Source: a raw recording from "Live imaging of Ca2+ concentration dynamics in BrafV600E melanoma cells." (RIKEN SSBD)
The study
The authors ask what triggers Ca2+ transients in mouse tumour cells, using these transients as a proxy for prostaglandin E2 secretion. The collection includes intravital tumour imaging, recordings of cultured melanoma cells given thromboxane receptor agonists, and whole-mouse bioluminescence.

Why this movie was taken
It is one of the intravital recordings, here of a subcutaneous tumour of parental 4T1 mouse breast cancer cells expressing GCaMP6s, seen by two-photon microscopy (930 nm) in a skin flap of an anaesthetised mouse. Tumour age is not recorded (usually 3-5 days after implantation). No stimulus or drug is recorded. Green is GCaMP6s: a cell brightens when cytosolic Ca2+ rises, but steady brightness can reflect expression level or autofluorescence. Blue is second-harmonic signal, mainly collagen. Channel identities are inferred; a third, unlabelled channel is not shown. There are 31 frames, one every 60 s, over 30.1 min, so shorter events may be missed or appear in one frame only. Each is a maximum projection of 3 planes 5 µm apart, lightly smoothed, at fixed contrast; 0.828 µm per pixel, field about 424 µm wide. Motion and focus drift are not corrected, so shifts, streaks or doubled edges can come from the animal.

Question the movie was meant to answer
Does Ca2+ signal change over time in individual 4T1 cells in a living tumour and, if so, where and when?

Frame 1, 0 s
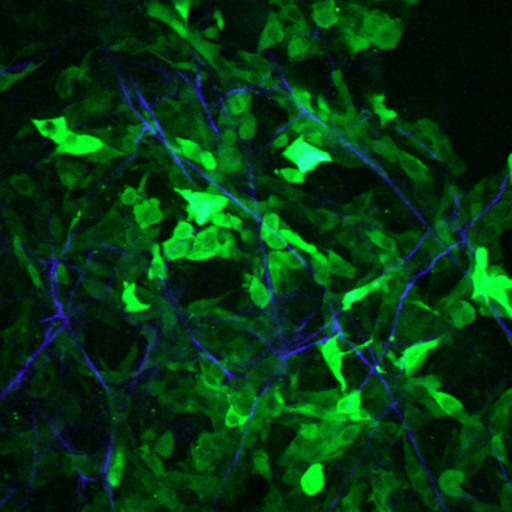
This living 4T1 tumour mixes carcinoma cells with host stroma. The cancer cells carry GCaMP6s, while immune cells, fibroblasts and vessels are unlabelled and may occupy some of the dark gaps. Thin collagen strands, seen by second harmonic, branch between the cells, and several elongated tumour cells lie along them, as expected of cells that adhere to matrix fibres.

Like other cells, tumour cells keep cytosolic Ca2+ near 100 nM by pumping it out or into the ER. Receptors that activate phospholipase C, or channels in the plasma membrane, can raise it within seconds. Ca2+ can then activate cytosolic phospholipase A2, which frees arachidonic acid for prostaglandin E2 synthesis; hence the authors' use of transients as a proxy. With no recorded stimulus, the movie tests for spontaneous activity, though one-minute sampling will miss brief spikes.

At the start the population is very uneven. Most cells are dim, many with a darker nucleus that fits a largely cytosolic reporter at modest signal. A scattered minority, angular, spindle-shaped or rounded, is intensely bright, often with no visible nuclear shadow. These could have high Ca2+, but strong expression, damage with sustained Ca2+ loading, or autofluorescent host cells would look the same. Only change over time can separate transients from steady brightness.

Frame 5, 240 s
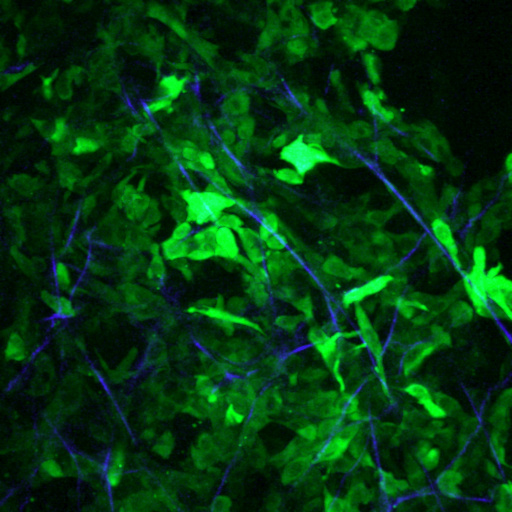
Some tumour cells hold a high GCaMP6s signal without interruption. The large angular cells in the upper and central tumour, the rod-shaped cell beside the fibre and the cluster at the right edge stay bright in every sample over four minutes. That is longer than a typical single Ca2+ spike, so high expression, sustained Ca2+ loading or autofluorescence is likelier, although rapid repeated spikes could be missed.

Other cells change. A spindle-shaped cell bordering the dark central gap is dim at first, brighter by 60 s and brightest now, and a rounded cell in the central cluster brightens while several neighbours change little. A triangular cell at the end of a short fibre left of the collagen hub is briefer: dim at 60 s, intensely bright at 120 s and lost again by 180 s, while that fibre stays recognisable, as in a Ca2+ spike lasting under two minutes. An elongated lower-right cell dims by 120 s and refills by 180 s with its outline kept. Ca2+ entry or ER release could explain these.

Other losses, including the rounded cell deep in the lower tumour by 60 s, are less secure, because the collagen hub sharpens and fades as tissue moves through the imaged depth. No wave spreads between neighbours.

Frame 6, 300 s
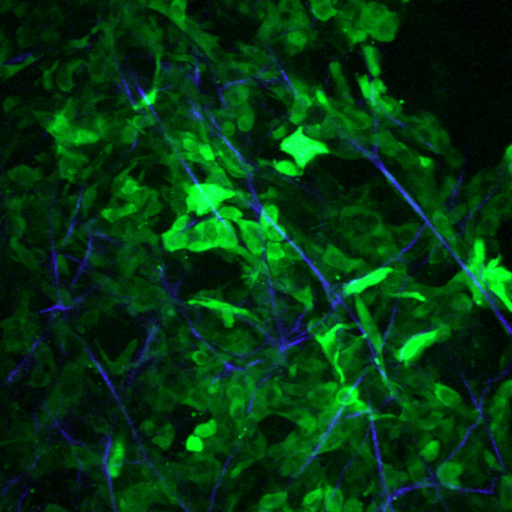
The rounded cell in the central cluster now looks more like one that had a Ca2+ transient: after brightening through 240 s, it has dropped to about its neighbours' level and a nuclear shadow is visible. The large angular cell above it stays bright, so the fall is not a general dimming. Ca2+ was probably pumped back into the ER or out of the cell, although a collagen fibre now crosses this cell, so a change in imaged depth could contribute.

Other cells change independently. An elongated cell in the lower right tumour brightens sharply along most of its body, while an oval cell beside the long right-hand fibre dims but remains recognisable. These are candidate Ca2+ rise and recovery, each within one sampling interval, with no wave linking them.

The paired rounded cells newly bright in the lower tumour are a further candidate rise, because the nearby fibre and cell outlines change little across this step. The ring-shaped cell beside the reappearing fibre is less convincing, since tissue moving through focus could have brought both into view.

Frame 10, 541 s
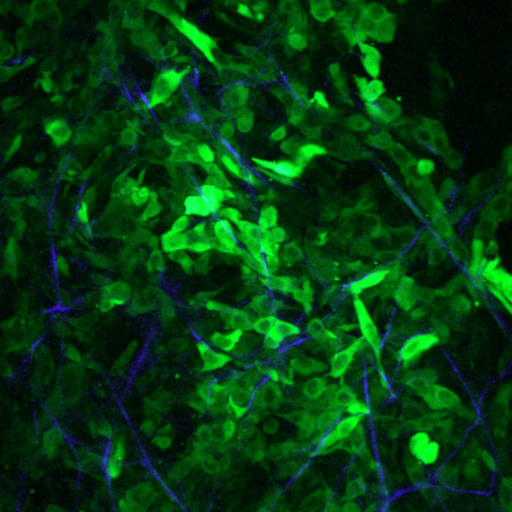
Several tumour cells now give clearer evidence of Ca2+ change. The rounded cell touching the collagen hub is a dim ring at 300 s, bright at 421 s, and a dim ring again at 481 and 541 s, as in a transient lasting under about two minutes. The spindle cell below the rod-shaped cell keeps its outline but brightens only after 421 s, through 481 s to now. Its slower rise suggests sustained or repeated Ca2+ entry or ER release, although the fibre beside it fades by 541 s, so depth may add to the last step. The rod-shaped cell stays bright throughout.

The elongated lower-right cell probably fires repeatedly: it is bright at 300 and 421 s, only partly lit at 481 s and refilled at 541 s, with its outline kept and nearby fibres little changed. Its dip at 361 s coincides with a depth shift and is less secure. A pair of rounded cells further down brightens abruptly at 541 s while the collagen network barely alters, another candidate rise.

The large upper star-shaped cell gradually loses much of its upper body, leaving a curved profile. Collagen at 300 and 421 s matches closely, so retraction or local cell movement explains this better than a shift of the whole tissue. No wave links these cells.

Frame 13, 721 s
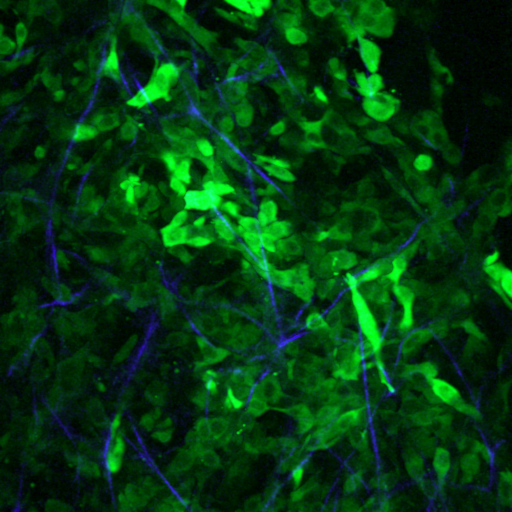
The spindle-shaped cell below the rod-shaped cell is holding its Ca2+ rise: it reaches full brightness by 601 s, losing its nuclear shadow, and is still bright now. Including the earlier climb, nearly five minutes of elevation suggests sustained entry or repeated ER release rather than one spike. The rod-shaped cell above, earlier called steadily bright, fades by 661 s and further now, although its fibre stays visible, so it may be recovering, or partly leaving focus. The elongated cell to the spindle's right, which had been firing repeatedly, drops by 601 s and stays a dim outline with a nuclear shadow, probably after Ca2+ was pumped back out. These differing time courses argue against one shared Ca2+ wave.

An angular cell at the collagen hub is bright at 541 s, dim at 601 s, bright at 661 s and dim again now. The hub alternately sharpens and fades, so depth may contribute, but the wider collagen pattern changes little from 601 s onward, and brief repeated Ca2+ rises are at least as likely. Two rounded cells between the hub and the spindle are intensely bright only at 601 s; when nearby collagen closely matches again at 721 s they are dark, as in spikes lasting under two minutes. The star-shaped profile bright at 601 s in the upper tumour lies above the fading original and is probably a neighbour.

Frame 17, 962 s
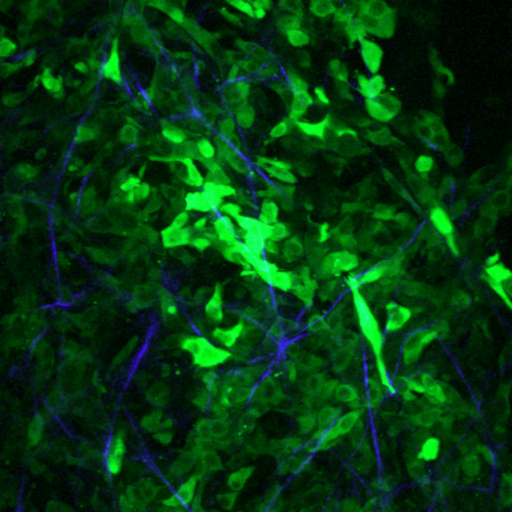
An oval tumour cell just above the spindle cell's upper tip now gives the clearest Ca2+ transient so far. It is dim at 721 and 781 s, intensely bright throughout its body at 841 s, and mostly back down by 902 and 962 s. Its outline persists, and the collagen at 841 and 962 s matches closely, so depth alone explains this poorly. Rapid release or entry followed by pumping would fit, with the elevation probably lasting under two minutes and no visible spread.

The elongated cell to the spindle's right rises again: a dim outline at 721 s, it fills at 781 s, is partly lit at 841 s and has faded by 962 s. The triangular cell on the short fibre left of the collagen hub, dim at 841 s, is intensely bright now at closely matching depth, another probable rise. These cells act at different times.

The spindle cell stays bright, extending its elevation to about nine minutes since 421 s. Whether it is active signalling or Ca2+ overload remains unresolved. In the central cluster, a cell at the fibre crossing brightens from 841 s, but the bright strip below it at 962 s may be another cell entering focus.

Collagen arcs appear at 902 s and fade by 962 s, showing depth movement. The rod-shaped cell brightens at 902 s, so its earlier fade is weaker evidence of recovery.

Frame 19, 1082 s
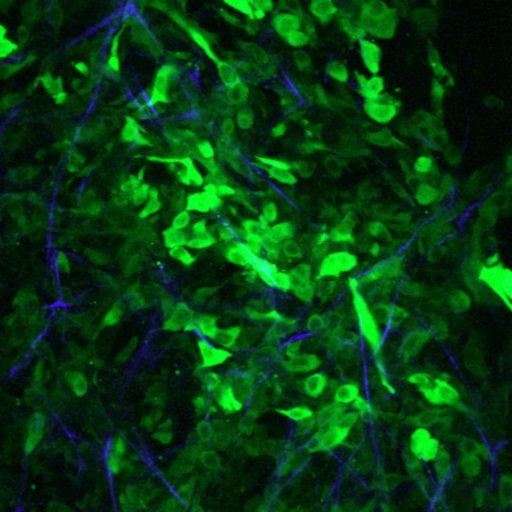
The oval tumour cell above the spindle cell's upper tip has a second Ca2+ rise. It stays dim through 1022 s and is intensely bright throughout its body now, with its nuclear shadow lost, about four minutes after its first peak. Repeated release from refilled ER stores, or intermittent Ca2+ entry, could explain this. The tissue changes depth at this step, but the collagen around the cell now closely matches 781 s, when the same outline was dim, so depth is a poor explanation for the recurrence. The spindle cell below stays bright, extending its elevation to about eleven minutes.

The triangular cell left of the collagen hub dims at 1022 s, when collagen arcs return, and is intensely bright again now; its signal may have stayed high while depth changed. Several lower-tumour cells, including two ring-shaped ones and a small spindle, brighten or appear together as the collagen hub disappears, so movement through focus may contribute. The small spindle was absent at 781 s, at comparable depth, so it is also a candidate rise rather than merely a new plane. The rod-shaped cell's disappearance, and the replacement of the large angular cell at the central fibre crossing as its vertical fibre fades, fit the depth change. No spreading front links these cells.

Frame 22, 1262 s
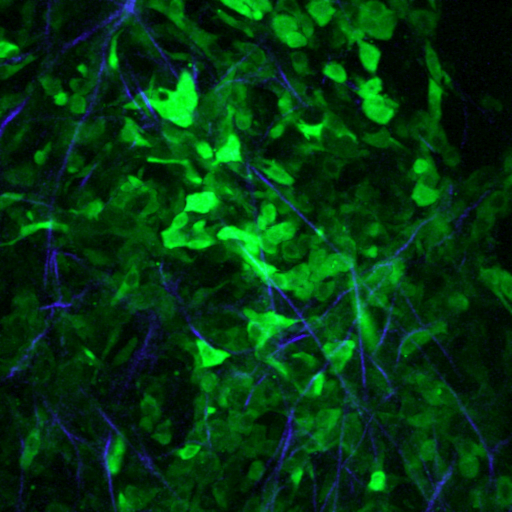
The oval cell above the spindle's tip probably recovers again: it is still intensely bright at 1142 s but dim by 1202 s, where an oval body with the same lower edge persists beneath a newly visible fibre. Its second rise therefore spans at least 1082-1142 s, although the fibre's arrival shows some depth change. The spindle cell can no longer be read as holding its Ca2+ rise: bright to 1142 s, about twelve minutes after brightening began, it blurs at 1202 s and is a dim streak now, as expected of a cell leaving focus.

Individual cells keep flickering. The ring-shaped and small spindle cells that lit up in the lower tumour dim or vanish by 1142 s while collagen closely matches, as in short transients. Large angular cells in the upper tumour, a branched cell beside the hub and a club-shaped cell at the upper end of the central bright strip brighten only now, although the collagen is nearly unchanged from 1202 s, so Ca2+ rises explain them better than refocusing.

The oval cell beside the short lower-left fibre brightens modestly at 1202 s, but it was also brighter whenever the collagen arcs came into view, so depth explains it better. The triangular fibre-bound cell stays bright throughout. No wave is visible.

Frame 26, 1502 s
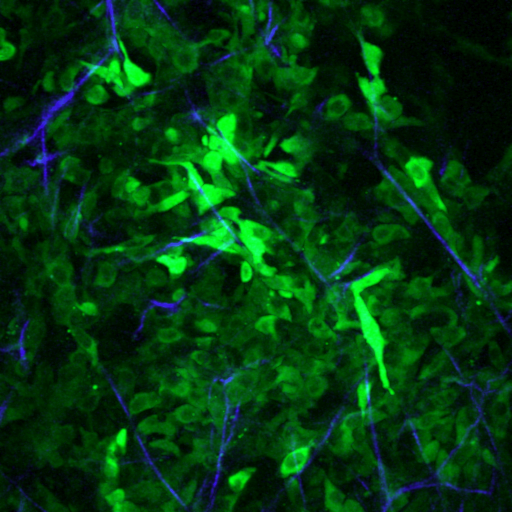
Brief Ca2+ rises come and go in separate cells while the imaged depth is at its steadiest, from 1262 to 1382 s. Large angular cells in the upper tumour, bright at 1262 s, are dark again by 1322 s. Others light up only at 1322 s, and the paired rounded cells at lower right are bright at 1322 s, dim at 1382 s and bright again at 1442 s. Release or entry followed by pumping within about a minute or two would fit; no front connects them.

A longer rise begins in the two-pointed cell beside the upper end of the oblique central fibre. It is dim through 1322 s, fills with signal at 1382 s and remains largely filled at 1442 s, while the fibre changes little at the rising step. The triangular fibre-bound cell, earlier steadily bright, dims by 1382 s and regains a nuclear shadow, a possible recovery; its changed profile at 1442 s leaves this uncertain.

The spindle-shaped cell probably still has high GCaMP6s signal: at 1502 s an intensely bright spindle reappears where the streak lay, with the rod-shaped cell at its upper end. This supports loss of focus, rather than recovery, around 1202 s, but cannot show that Ca2+ stayed high between. The wholesale replacement of cells and collagen at 1502 s is tissue displacement, not a shared Ca2+ response.

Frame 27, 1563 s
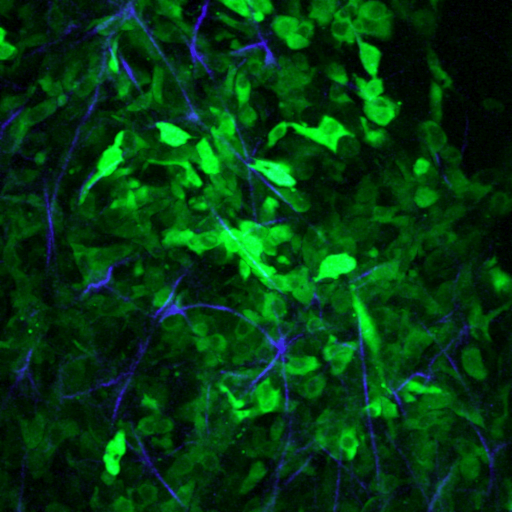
Most of the brightness change in this interval comes from the tumour moving back through the imaged depth, not from a shared Ca2+ response. A collagen hub and connecting arc appear in the lower centre, and the rounded bright cells on the oblique fibre give way to dimmer profiles and differently shaped bright cells. The spindle cell shrinks to a blurred, dimmer streak as a neighbouring fibre sharpens, so loss of focus again explains it better than Ca2+ clearance.

The best candidate Ca2+ rise is the oval cell above the spindle's upper tip, the one already bright at 841 s and again at 1082-1142 s. It now fills to its full outline for a third time. At 902 s, when the same collagen arc was in view, this outline was much dimmer, so repeated release or entry is likely, though the exact start is hidden by the displacement at 1502 s.

The forked cell beside the central fibre crossing is the cell that filled at 1382 s and stayed largely filled at 1442 s, so its brightness now fits continued elevation seen again in focus rather than a new rise. The ring-shaped cell below the upper-right bright pair was also bright before the displacement, so it has probably just returned. No wave is visible.

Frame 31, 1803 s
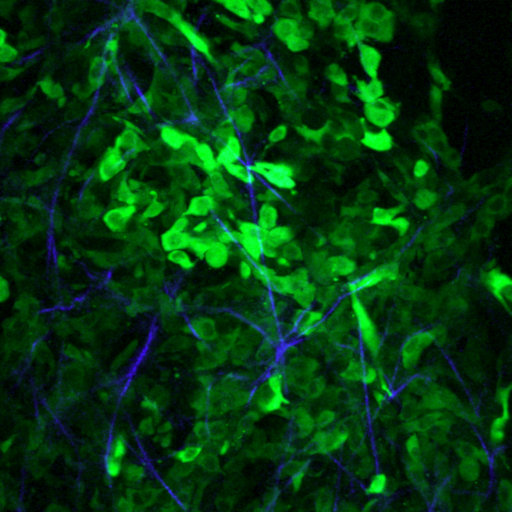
Individual tumour cells are again changing Ca2+ independently, and the tumour returns to matching depths, so like can be compared with like. The collagen arc recurs at 1563 and 1683 s, and the long vertical fibre at 1623 and 1803 s.

In both pairs, the oval cell above the spindle's upper end falls, from intensely bright at 1563 and 1623 s to dim at 1683 and 1803 s. This ends its third rise, after those at 841 s and 1082-1142 s, and its outline persists, so Ca2+ was probably pumped back into the ER or out. In both pairs, the angular cell below the upper-right ring-shaped cell brightens and stays bright while that neighbour changes little, suggesting sustained entry or repeated release.

Shorter rises continue. The elongated cell to the spindle's right is dim at 1623 s, bright at 1683 s and dim again at 1803 s, and the paired rounded cells at lower right are bright only at 1623 s. Cells left of the central fibre crossing, dim at 1623 s, brighten at 1803 s at matching depth and are probable new rises.

The forked cell and the spindle stay bright at both depths, as in prolonged Ca2+ loading or high expression. Opposite changes in separate cells, without a wave, favour cell-by-cell signalling; prostaglandin E2 release itself is not shown.

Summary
In this living 4T1 tumour, carcinoma cells lie among collagen fibres and unlabelled host tissue. Each cell normally keeps cytosolic Ca2+ low by pumping it out or into the ER; release or entry raises it and brightens GCaMP6s. Most cells are dim at any moment, but the population flickers: between samples at closely matching depth, about ten places brighten at least 2.5-fold and a similar number dim. Most flashes are over within one or two samples.

Some cells fire repeatedly. The oval cell above the spindle's tip is intensely bright at 841 s, at 1082-1142 s and at 1563-1623 s, and dim between. The elongated cell right of the spindle is bright at 300, 421 and 541 s, dim from 601 s, then bright again at 781 and 1683 s. A lower-right pair flashes at 1322, 1442 and 1623 s. Others stay raised for minutes: the spindle from 481 s to 1142 s and again at 1502 s, a forked cell from 1382 s and an upper-right angular cell from about 1683 s. Movement through focus, greatest at 1502 s, explains many other changes. No wave appeared.

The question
The movie answers it well for individual cells. Ca2+ signal does change, at scattered places and throughout the half hour. The strongest evidence is the oval cell's rises (781, 841 and 962 s; 781 with 1082 s; 1623 with 1803 s), the flashes at 1262 and 1322 s while collagen barely changed, and the upper-right angular cell's rise at matching depths (1563 with 1683 s; 1623 with 1803 s). The spindle's rise (481-601 s) is slower and less secure, because tissue drifted then and its brightness depends strongly on focus. Rises were no more clustered among neighbours than expected by chance. True frequencies and durations remain unknown: samples are a minute apart, depth is uncorrected, and there is no Ca2+-independent label. The movie shows neither the trigger nor prostaglandin E2 release.

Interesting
1. The oval cell fires three times, with starts about four and eight minutes apart. ER refilling between releases could set the minimum interval. I am fairly confident of the recurrence, because its outline is unchanged and collagen matches, but not of the mechanism. Faster recording, then blocking store-operated entry or IP3 receptors, would test it.

2. Brief spikes and plateaus of several minutes coexist in one tumour. Plateaus could be sustained entry, unresolved rapid spiking or Ca2+ overload before death. My confidence in the two patterns is moderate. Faster volumetric imaging with a Ca2+-insensitive reference and a death dye would separate the causes.

3. Not every flash need mean secretion. In MDCK epithelial cells, only about one in ten Ca2+ transients evoked prostaglandin-driven PKA activation in neighbours, with a Ca2+ threshold and a need for ERK activity; transients were also commoner in crowded cells [PMC10945702]. In this tumour, rises were no closer to collagen than tissue in general (median about 13 and 12 µm), so contact with fibres is not an obvious trigger. Whether the same rules hold in 4T1 is a guess. Imaging a PKA or prostaglandin E2 sensor beside GCaMP6s, with and without MEK inhibition, would test it.

